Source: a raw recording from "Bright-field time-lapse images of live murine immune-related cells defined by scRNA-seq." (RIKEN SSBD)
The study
The depositors filmed single live mouse cells, then isolated them with an automated cell picker and assigned each a type by single-cell RNA sequencing. One set covers three cell lines (T cell, leukemia, hematopoietic progenitor), the other primary blood mononuclear cells. No treatment, stimulus or control condition is recorded; medium, temperature and substrate are unknown.

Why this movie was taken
It is one of many recordings pairing a cell's appearance with its sequenced type, and was not chosen for any event. This cell was typed as the hematopoietic progenitor line; the lines were imaged as a mixture (inferred from the file name). Greyscale bright field, Nikon Ti2-E, 20x objective, one focal plane, no fluorescent marker: brightness is optical contrast and depends on focus. 30 frames, 1 min apart, 0 to 29 min. The field is a 32 x 32 µm crop, enlarged 4x (0.08 µm per pixel as shown; original 0.32 µm), with fixed contrast and no frames dropped or averaged. The crop appears re-centred on the cell in each frame (inferred), so travel cannot be read from position and neighbours may shift. Any other cell in view is of unknown type.

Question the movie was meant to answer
What do the outline, size and internal texture of a live cell of this type look like in bright field, and do they change over 29 min?

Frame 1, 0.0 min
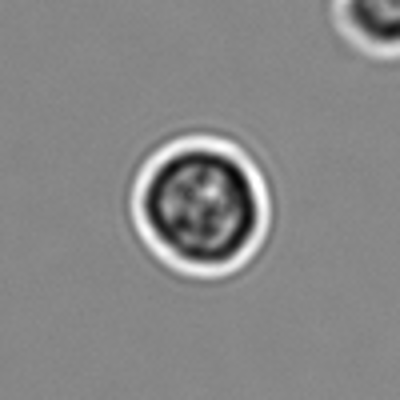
The cell is a mouse hematopoietic progenitor-line cell, typed by sequencing after filming. Cells like this generally grow in suspension: a large nucleus fills much of the volume, wrapped in a thin layer of cytoplasm with mitochondria and vesicles. A contractile actomyosin cortex under the membrane, together with osmotic pressure, pulls an unattached cell toward a sphere, while local cortical weakening or actin assembly can produce blebs, ruffles or a uropod. With no stimulus recorded, the movie probes baseline behaviour: whether this cell holds its shape, size and internal arrangement over 29 min.

At the start the cell is rounded and compact, about 9 µm across, with a continuous sharp edge that suggests an intact membrane. Its outline is slightly angular, flattened along some stretches, so cortical tension is probably not perfectly uniform; no bleb, protrusion or cleavage furrow is visible. The interior is mottled with dark and bright patches about a micron wide, probably organelles, vesicles and nuclear texture, though without a label and at one focal plane the nucleus cannot be outlined, and each patch's brightness depends on its depth. Nothing suggests lysis or fragmentation. A second rounded cell of unknown type lies more than a cell diameter away, with a gap of about 12 µm and no contact between them.

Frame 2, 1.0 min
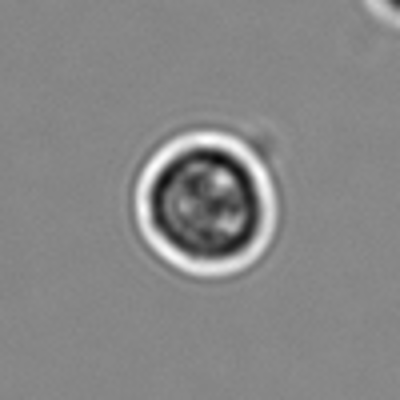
The cell keeps its size, its intact edge and almost exactly its outline, while its interior changes only in part within a minute. The bright patch near the upper right is still there, but the dark patches on the side away from the neighbour have faded and the side toward it looks brighter. Organelles carried by motors or stirred by cytoplasmic fluctuations could shift a micron or so this fast, but so could slight tilting or a small focus change. The outline has turned by no more than a few degrees, so rolling in the image plane is not needed here.

A faint, low-contrast feature about 2 µm across has appeared just outside the edge, on the side facing the neighbour. It may be a thin ruffle or small membrane protrusion, which would mean local actin assembly, but out-of-focus material drifting by would look similar; whether it persists and stays attached will help decide. The rest of the outline remains smooth and slightly flattened, so no broad change in cortical tension is evident. The neighbour is now about 3 µm farther away; which cell moved, and whether actively, is unknown.

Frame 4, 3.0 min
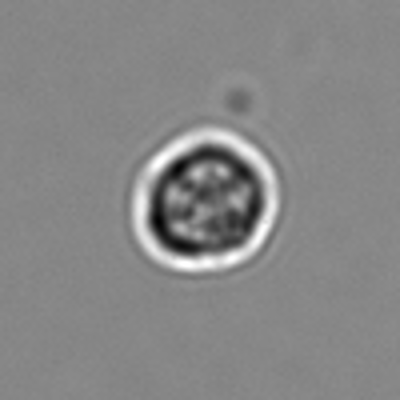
The cell is changing shape slightly while its overall size, about 9 µm, holds, so the cortex is probably redistributing tension rather than the cell swelling or shrinking. The flattened stretch shifts: at 2 min a shallow flattening lies beside the faint external feature, and by 3 min several straighter sides meet at blunt corners, giving a roughly pentagonal outline. Actomyosin remodels on this timescale, but an already angular cell rolling over would show new sides too, and the internal pattern, again different each minute, fits either. The edge stays continuous, with no bleb or furrow.

The external feature still hugs the edge at 2 min, but at 3 min a round, blurred body about 2 µm across sits clear of the membrane. If it is the same object, the ruffle suggested earlier is less likely than a loose particle or a shed vesicle, although a tether thinner than this optics resolves cannot be excluded. The neighbour has left view, so contact does not explain the shape change.

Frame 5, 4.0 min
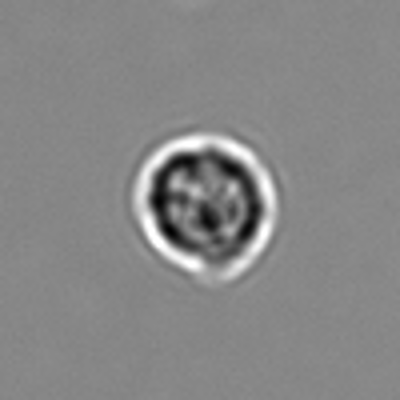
The cell has drawn one short stretch of its surface into a blunt point while the rest rounds up, so the deformation is now local rather than spread over several corners. The point lies on the side roughly opposite the external body seen at 3 min. There the bright rim is interrupted over about 1-2 µm, and faint grey material sits at the tip. A small bleb or ruffle, where the cortex has weakened or actin is pushing outward, could do this, and so could the start of a uropod-like tail.

The external body has left its earlier place. A faint blurred object at the field edge, further out on that side, is probably the same body drifting away, which makes a loose particle or shed vesicle likelier than an attached ruffle. Membrane rupture is unlikely, because the cell keeps its size of about 9 µm and its strong internal contrast. The interior has rearranged again, with a compact dark patch now between the centre and the point, which fits either organelle movement or rotation.

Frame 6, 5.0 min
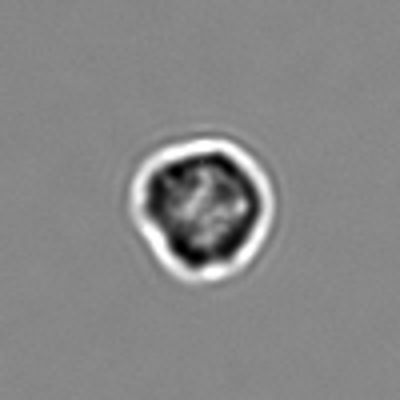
The cell has closed the rim gap at its blunt point within a minute, and the point has shrunk to a low corner about 30° round the edge from where it stood, so a developing uropod is now less likely. A small bleb could be withdrawn this fast: in other cells a bleb swells for about 10-30 s, then a cortex reforms under it and draws it back over one to two minutes (PMC4632591). Rolling could also have carried the point sideways or out of the plane of focus. The continuous edge and steady size of about 9 µm further weaken rupture.

The cell is strongly angular again. The flank beside the former point, already flattened at 4 min, is now indented, and another stretch is flattened, which fits shifting cortical tension or a new side rolling into view. The compact dark patch is gone and a pale band crosses the interior, which again does not separate organelle movement from rotation.

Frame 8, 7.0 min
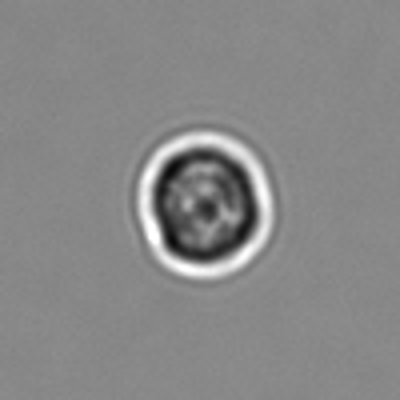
The cell smooths its corners but does not become a sphere: the contour turns from angular into an oval about 8.3 by 9.4 µm, roughly 11% longer than wide. Cortical tension is probably evening out at the corners while the cell as a whole stays stretched along one axis. By 6 min the indentation seen at 5 min is shallower and lies about 20-25° further round the flank, in the same sense as the corner beside it moved a minute earlier; by 7 min it has hardly moved again and remains a flat to slightly dented stretch.

Actomyosin turnover could let the cortex even out its contours this fast. Rolling could instead present a smoother side, and a small focus shift, suggested by the softer contrast at 7 min, could blur fine corners. The blunt point has not returned, further weakening a stable uropod.

The pale band has broken up and a dark spot about 1 µm wide now sits near the centre. It may be an organelle or nuclear structure, but the ring-like pattern around it could be partly optical. With size steady and the edge unbroken, nothing suggests swelling, lysis or division.

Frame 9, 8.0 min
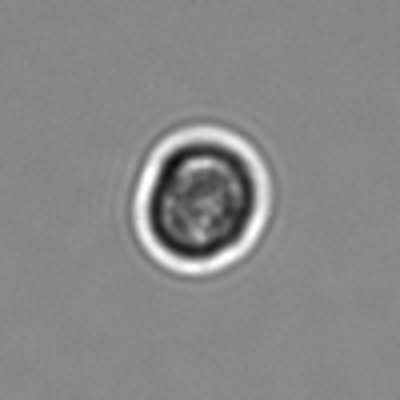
The cell's outline turns by about 30° clockwise in a minute while keeping its form: an oval now about 15% longer than wide, with a flattened flank beside it. The stretch that was flat to slightly dented on the left side at 7 min has moved up toward the upper left, and the long axis has tipped by a similar amount. A small dent also shows on the lower flank roughly opposite. The smoothing at 7 min was therefore not steady relaxation toward a sphere.

A turn of the whole cell explains this simply, because the contour is carried round nearly unchanged. A band of stronger actomyosin contraction travelling round the cortex could do the same, as contraction waves are known to circle other rounded cells (PMC8982894). The interior does not decide between them: its pattern shows no matching turn, but it changes so much from minute to minute that a turn could be hidden by tilting or focus, and the pale arc that has brightened under the upper edge may be partly an optical echo of the rim.

The dark central spot has gone after a minute, replaced by a broader, fainter dark patch beneath the arc, so a stable central organelle is unlikely unless it left the focal plane. Size holds near 9 µm with an unbroken edge.

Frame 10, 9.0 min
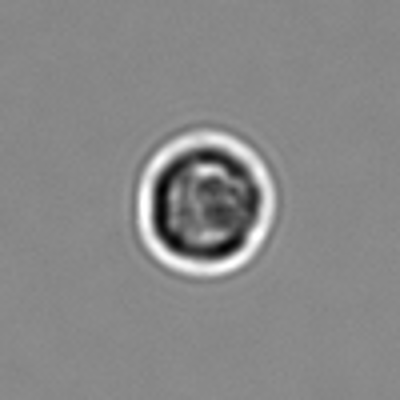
The cell becomes rounder, its elongation falling from about 15% to about 5% in a minute, while its size holds near 9 µm. Tension probably evens out along the former long axis, although a tilt that foreshortens that axis would look the same. The flattened left flank is gentler and a narrow dent remains on the lower right, further round the edge than the small dent of a minute earlier.

The turning seen between 7 and 8 min does not continue here. The narrow dent and the straight stretch opposite have both moved the other way, but by unequal amounts, and the contour as a whole fits almost as well without any turn. Local slackening and tightening of the cortex, or a small tilt, therefore suit this minute better than a turn of the whole cell.

The pale arc under the upper edge has stayed in place, so it may be partly optical. Inside, darker patches now gather toward the dented half, and the pattern elsewhere has changed too, as tilting or organelle movement would produce. The unbroken edge gives no sign of blebbing, lysis or division.

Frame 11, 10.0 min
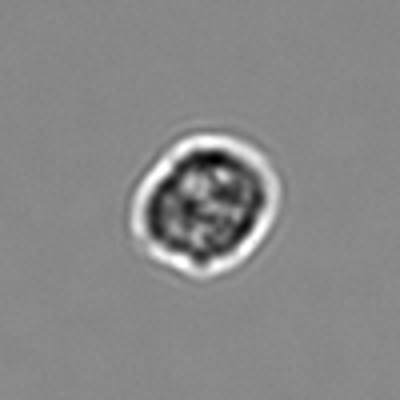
The cell has abruptly given up its near-round outline: it is now about 20% longer than wide, roughly 9.9 by 8.2 µm, and has pushed out a small local point, so its surface is still being actively remodelled, probably by the cortex. A nub about 1 µm wide projects between two straighter flanks, with dark cell material extending into it and the bright rim thinning but continuing around its tip. That suits a small bleb, where the cortex has locally weakened, or a short actin-driven protrusion.

Apart from the nub, the contour is close to that of 8 min turned about 30° clockwise: the flattened flank has reached the upper left and deepened, and the long axis has swung with it. The near-round shape at 9 min thus interrupted a slow turn rather than ending it. Gradual rolling of the whole cell or a contraction travelling round the cortex could produce this, while the nub needs a separate local cause, unless tilting has brought a hidden bump into view.

Near the nub, the rim fades over about 1 µm at a blunt corner, as at 4 min; with strong internal contrast kept, rupture is unlikely. The pale arc has broken into separate patches amid a sharper mottled interior, from organelle movement, tilting or a focus change.

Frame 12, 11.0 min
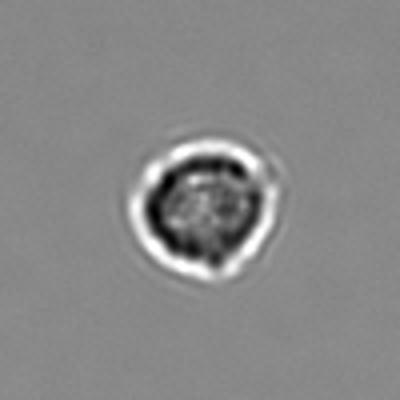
The cell keeps its small nub for a second minute while a new disturbance opens elsewhere on its surface, so cortical remodelling now seems to involve at least two sites. The nub sits about 1 µm further along the edge and still holds dark cell material, though the rim at its tip has faded. It has outlasted the blunt point at 4 min, but two frames cannot separate a slow bleb from a short actin-based protrusion. Meanwhile the dent on the upper left and the blunt end beside it have shifted by about 15-20°, also a micron or so, in the opposite sense to the nub. Rigid in-plane turning would move them all the same way, so it cannot be the whole explanation; parts of the surface are moving relative to each other.

On the upper flank, the bright rim and the dark band inside it are interrupted over about 1 µm, with faint material just outside: probably a thin bleb or ruffle, or possibly attached debris. The earlier rim gap has closed. Size stays near 9 µm, arguing against rupture.

Inside, the coarse patches give way to finer, weaker texture, from organelle movement, tilting or focus. A pale arc again lies under the upper edge, which makes a partly optical origin more plausible.

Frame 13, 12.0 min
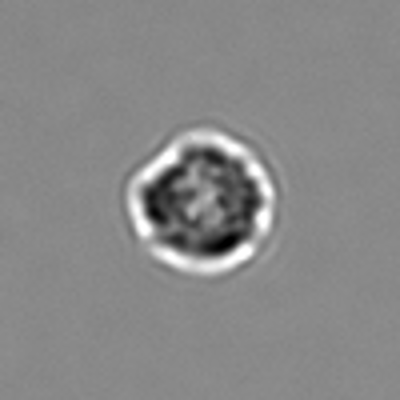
The cell has withdrawn its nub within a minute, and the surface there is now a smooth curve backed by a thick dark band. The nub lasted about two minutes, which fits a small bleb being pulled in by the reassembling cortex or a brief actin-based protrusion, and argues against a stable uropod. The upper-flank disturbance has also closed, without its outside material.

The dent on the opposite flank stays in nearly the same region but broadens into a long, slightly concave stretch, while the blunt dome beside it moves on by about 10° in the sense in which the contour has turned since 5 min. With one site relaxing while the other deepens, local cortical change is acting on top of any slow turn of the cell, although tilting could still hide the nub.

The rim is interrupted at new sites on both lower flanks; size near 9 µm and strong internal contrast make rupture unlikely. Coarse patches and a pale central region replace the fine texture, as at 10 min. The pale arc has gone again, so it probably depends on the cell's focus or orientation rather than marking a fixed organelle.

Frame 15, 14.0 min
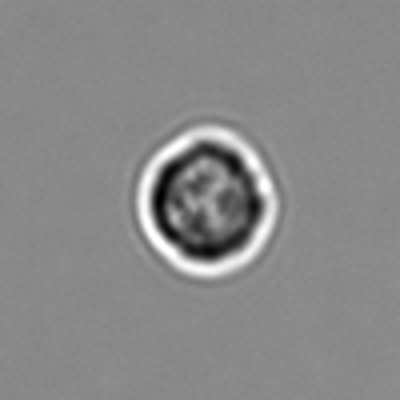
The cell holds its angular shape for one more minute and then relaxes into a smoother oval, about 9% longer than wide, again without settling into a sphere. At 13 min the long concave flank is as deep as before and lies slightly further round, the end of a slow drift that has carried this flattened side by about 100° since 5 min, near 13° per minute, with the long axis turning alongside. Straight sides also meet at a blunt corner on the lower edge, with a compact dark patch behind it.

By 14 min that pattern has ended: the corner has rounded off, the former dent is almost straight, and the long axis has jumped to nearly perpendicular. A new contour rather than a further turn suggests that the cortex slackened at the dent while tension evened out around the corner, though tilting could also present a smoother side. The drift itself could be slow rolling or a travelling band of contraction.

Both rim gaps on the lower flanks have closed by 13 min, further weakening rupture. A small irregularity remains on the right-hand flank at 14 min, where the rim is beaded beside a blunt corner. The interior now shows a few dark patches on a paler centre inside an almost continuous dark band. This resembles a nucleus ringed by cytoplasm, but focus could produce the band. Size remains near 9 µm, with no furrow or sign of lysis.

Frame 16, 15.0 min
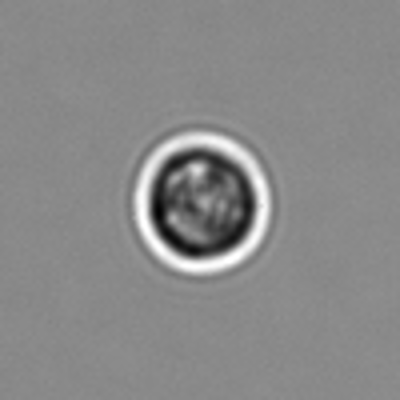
The cell rounds up within a minute into its smoothest outline so far, so cortical tension has probably become nearly even around the surface. The blunt corners and straight flanks of 14 min are gone, and the beaded irregularity on the right-hand flank has given way to a continuous rim, as expected if a small bleb or fold there was drawn back in. Slight elongation remains, by about 5%, so the cell is not quite circular in this plane.

The cell is also a few percent narrower. Bumps retracting into a compact body could do this without losing volume, but a focus change could too. Blur alone is a weaker explanation for the smoothing, because the interior now shows finer texture than before. Tilting remains possible.

The pale centre with a few dark patches has been replaced by small, scattered spots, weakening its reading as a nucleus, although the dark band around it persists. One frame cannot show whether this rounding will last; no furrow suggests division.

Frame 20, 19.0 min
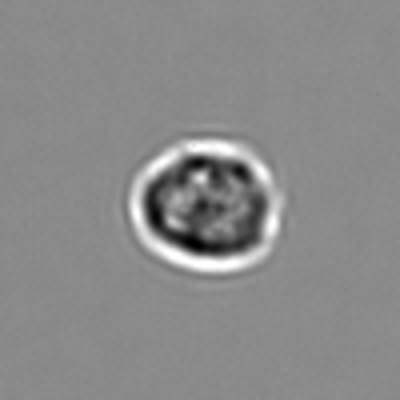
The cell stays nearly round for about two minutes, then quickly loses that symmetry, so its rounding was a pause between bouts of surface remodelling. A shallow flattening at 16 min has gone by 17 min. By 18 min straight sides meet at blunt corners, and by 19 min the cell is an angular oval about 10 by 8 µm, some 20-25% longer than wide.

The projected area also swings: it falls by about 5-8% at 18 min, to its smallest so far, then rises by about 9-13% at 19 min. True volume change this fast and reversible is unlikely without an osmotic shock; an elongated cell standing partly on end and then lying flat would do this, as would pulling in and flattening of its surface, with focus contributing. Rupture or lasting swelling is not supported.

The elongation points toward one disturbed flank, where the rim breaks over about 1-2 µm at 18 min and stays thin and uneven at 19 min. Local cortical weakening with a small bleb, or a short actin-driven ruffle, could produce this. Alignment with the long axis hints at brief polarisation, but two frames cannot establish it. Fine internal texture gives way to coarse patches, as it did in some earlier angular phases; focus may contribute.

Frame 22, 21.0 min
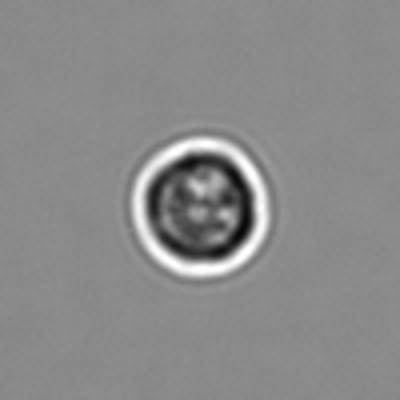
The cell stays elongated along nearly the same axis for a second minute before it recovers, while the disturbed membrane switches from one end of that axis to the other. By 20 min the flank disturbed at 19 min has closed into a smooth, almost straight edge. The opposite end, already drawn out but smooth at 19 min, is now a broad lobe set off by a notch on the upper flank, so the cell looks like a rounded triangle about 10 µm long. A dark band crosses the lobe's base about 1-2 µm inside its thinner rim. This suits a bleb in which membrane has moved outward from the older cortex, though a fold or organelles could also form the band.

By 21 min the lobe and notch have gone and the cell is nearly round, with an unbroken rim and only faint corners. Reassembled actomyosin probably pulled the lobe in, although turning or tilting could have moved or hidden it. The shared axis at 19 and 20 min fits brief polarisation, but with both ends disturbed in turn and the axis gone by 21 min, no stable front or rear is set up.

Projected area falls by only a few percent, arguing against rupture. Pale patches inside a thick dark band replace the earlier arcs and bright spots; focus may contribute.

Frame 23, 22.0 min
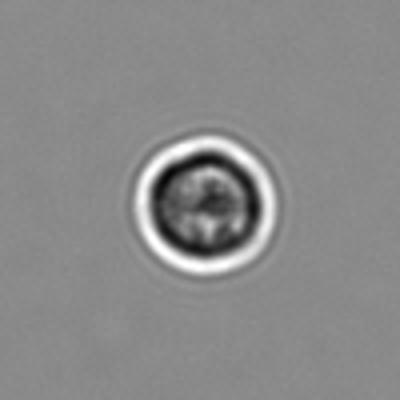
The cell stays nearly round for a second minute, so recovery from the lobe has held briefly, although its cortex is still not evenly tensioned. The faint corners along the lower half have smoothed into a continuous curve, while the straight upper-left stretch has become slightly concave beside a blunt crest. The cortex there may be tightening, or a slight tilt may be presenting a different profile. This dent is much milder than the notch at 20 min, and no lobe or rim gap accompanies it, so it does not amount to another bleb.

The interior changes more than the outline: the pale central spot has been replaced by a dark patch about 2-3 µm wide, with brighter material below it. Organelle movement, tilting or a small focus shift could each do this, and the patch cannot be identified as the nucleus. Size changes by only a few percent, and the intact edge gives no sign of division or lysis.

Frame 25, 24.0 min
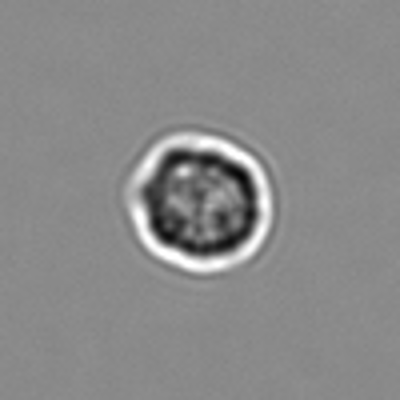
The cell starts another bout of surface remodelling after about two minutes near-round, again without a lasting change in size. By 23 min the mild dent at the upper left has filled out, while a shallow notch forms just across the crest. The crest itself barely moves, so cortical tension probably eases on one side and rises on the other, rather than the whole cell turning in the image plane.

By 24 min the left flank, smooth a minute earlier, has been drawn into a blunt point. The rim fades over about 1 µm at its tip and greyer cell material extends behind it, as in a small bleb or short actin-driven protrusion. A new dent lies on the lower left and the notch has become a shallow concavity, so several sites change together; tilting could also reveal some of them.

The interior now has finer texture despite the angular outline, which weakens the link between coarse patches and angular phases suggested at 19 min. Size near 9 µm and strong contrast argue against rupture.

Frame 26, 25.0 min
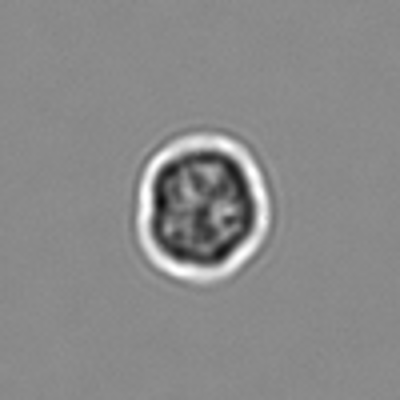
The cell pulls in its blunt point within a minute and its long axis switches to nearly perpendicular, so this bout of remodelling has moved on rather than ended. The left flank is now slightly concave where the point stood, and its rim has closed, as expected if reassembling actomyosin withdrew a small bleb and briefly overtightened there. Narrowing across that axis probably pushed cytoplasm toward the two ends: the cell is now roughly 10-13% longer than wide, much as before but in the other direction, while its projected area falls by no more than about 3%. Turning in the image plane alone would have carried the point elsewhere, but tilting could have hidden it and exposed a longer profile.

The upper-right concavity has nearly straightened, and a straight lower-right side now meets the right flank at a blunt corner, so tension is still uneven. Inside, a dark patch extends from the centre toward the lower end, from organelle movement, tilting or focus. The cell shows no equatorial furrow, so this elongation gives no evidence of division.

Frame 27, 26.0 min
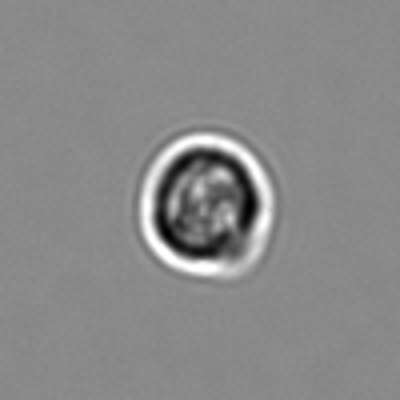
The cell rounds up over most of its surface while a small lobe opens on its lower-right flank, so remodelling has moved to another site. The concave left flank has filled out into a smooth curve, and the straight lower-right side of 25 min now bulges over about 2-3 µm, behind a thinner, fainter rim.

A bleb is the likeliest reading: tension around the rest of the surface would raise internal pressure, and cytoplasm would push out where the cortex tore or let go of the membrane. The dark band inside the rim is interrupted at the lobe's base, with one end bent inward and grey material running through the gap. At 20 min the band crossed the lobe's base, so this may be an earlier stage, or a fold seen at a different tilt. An actin-driven ruffle also remains possible.

The faint rim still closes around the lobe and size holds near 9 µm, arguing against rupture. The dark patch toward the lower end has dispersed, but the thicker dark band suggests focus contributes.

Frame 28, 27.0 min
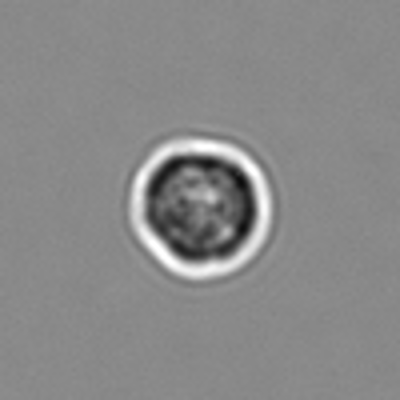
The cell pulls in its lower-right lobe within a minute, completing another short cycle of bulging and recovery. That flank was straight at 25 min, bulged at 26 min and is now a smooth curve with a bright, closed rim and a nearly continuous dark band behind it. This timing strengthens the bleb reading: a new actomyosin cortex probably assembled under the bulging membrane and drew it back. Tilting could also have hidden the lobe. A tiny nick in the dark band at the bottom, about 2 µm from the lobe's former base, may be a leftover fold or an unrelated wrinkle.

The cell is now almost as wide as it is long, but its lower-left flank has become straight to slightly concave, meeting the left side at a blunt corner, so cortical tension is still uneven. Projected area changes by only a few percent, again arguing against rupture.

Inside, finer, weaker texture replaces the coarse bright patches, through organelle movement, tilting or focus.

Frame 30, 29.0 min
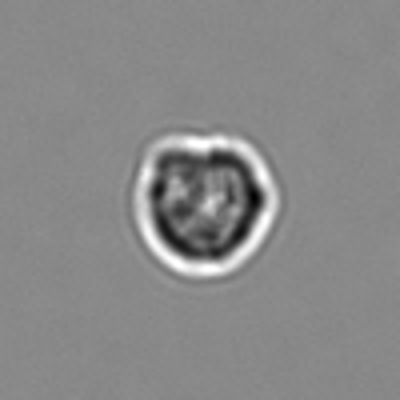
The cell ends the recording as it has behaved throughout, smoothing briefly and then deforming again within a minute. By 28 min the straight lower-left flank and the small nick at the bottom have gone, leaving a smooth oval about 9% longer than wide, as evenly spread cortical tension would produce; the nick was therefore transient.

By 29 min a shallow notch indents the upper side, and the right flank is drawn into a blunt corner with dark cell material behind it. Left of the notch, a broad shoulder has a greyer rim and a weaker dark band, probably a low bleb beside a contracted or folded stretch of cortex, although tilting could reveal the same profile. The lower half stays smooth, so the remodelling is local. Coarse patches return inside.

Projected area dips by up to 6% at 28 min and is about 7-10% larger at 29 min, a smaller version of the swing at 18-19 min, from shape, tilt or focus. Over 29 min the cell keeps its mean size and intact edge while its outline and texture change from minute to minute, with no lasting polarity, division or lysis.

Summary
This mouse hematopoietic progenitor-line cell keeps an intact edge and a width near 9 µm for 29 min, while its surface deforms and recovers repeatedly. The likely mechanism is an actomyosin cortex whose tension, working against internal pressure, pulls the cell toward a sphere. Where the cortex weakens or actin pushes outward, the surface bulges; reassembled actomyosin then draws it back.

The cell forms a blunt point at 4 min that has shrunk to a corner by 5 min, a nub at 10-11 min that is gone by 12 min, and a lobe at 20 min that is gone by 21 min. Another point at 24 min and a lobe at 26 min each withdraw within a minute. From 5 to 13 min a flattened flank and the cell's long axis drift round together by about 100°, near 13° per minute. Near-round pauses occur around 15-17 and 21-22 min, the strongest elongation at 19-20 min, and a notch and blunt corner mark 29 min. No lasting polarity, division or lysis appears. Without labels, cortical activity remains an inference, and tilting or rolling may contribute to individual changes.

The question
The movie answers this partly. The cell's outline is round to bluntly angular, with a sharp edge, and changes from minute to minute: near-round at 0 and 22 min, oval at 7 min, concave on one flank at 12 min, 20-25% longer than wide at 19 min, notched at 29 min. Its mean size does not drift: projected area stays within about 9% of its average, though it jumps by 9-13% between 18 and 19 min; volume was not measured. Its internal texture is mottled, sometimes coarse and sometimes finer, with no clear link to the outline, and no nucleus can be outlined. The outline result is clear, but organelle movement, rotation and focus cannot be separated inside. Three other cells of this line in the same dataset are larger, roughly 10-12 µm, and reshape even more, while one T-line cell filmed the same way stays nearly round with area steps under 2%, so the reshaping is not produced by the imaging. So few cells cannot show what distinguishes the lines.

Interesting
First, the cell makes bulges that last only one or two frames, at 4, 10-11, 20, 24 and 26 min. They could be blebs on a dynamic cortex, which in other cells swell for 10-30 s and retract over one to two minutes (PMC4632591). I am moderately confident; imaging every few seconds with membrane and F-actin reporters, with and without myosin inhibition, would separate blebs from ruffles and rolling.

Second, the contour drifts in one direction from 5 to 13 min. I am confident of the drift but not of its cause: slow rolling is simplest, yet the nub moves the opposite way at 10-11 min, and contraction waves travel round other rounded cells (PMC8982894). A surface-bound bead filmed with a myosin reporter would tell whether the whole cell turns or only the contraction moves.

Third, the long axis persists through 19 and 20 min while the disturbed membrane switches ends, and then the axis disappears, so the cell may polarise briefly without fixing a front and rear. Confidence is low, because tilting could do this. A volumetric movie of a gently anchored cell, with and without a chemokine it responds to, would test it.

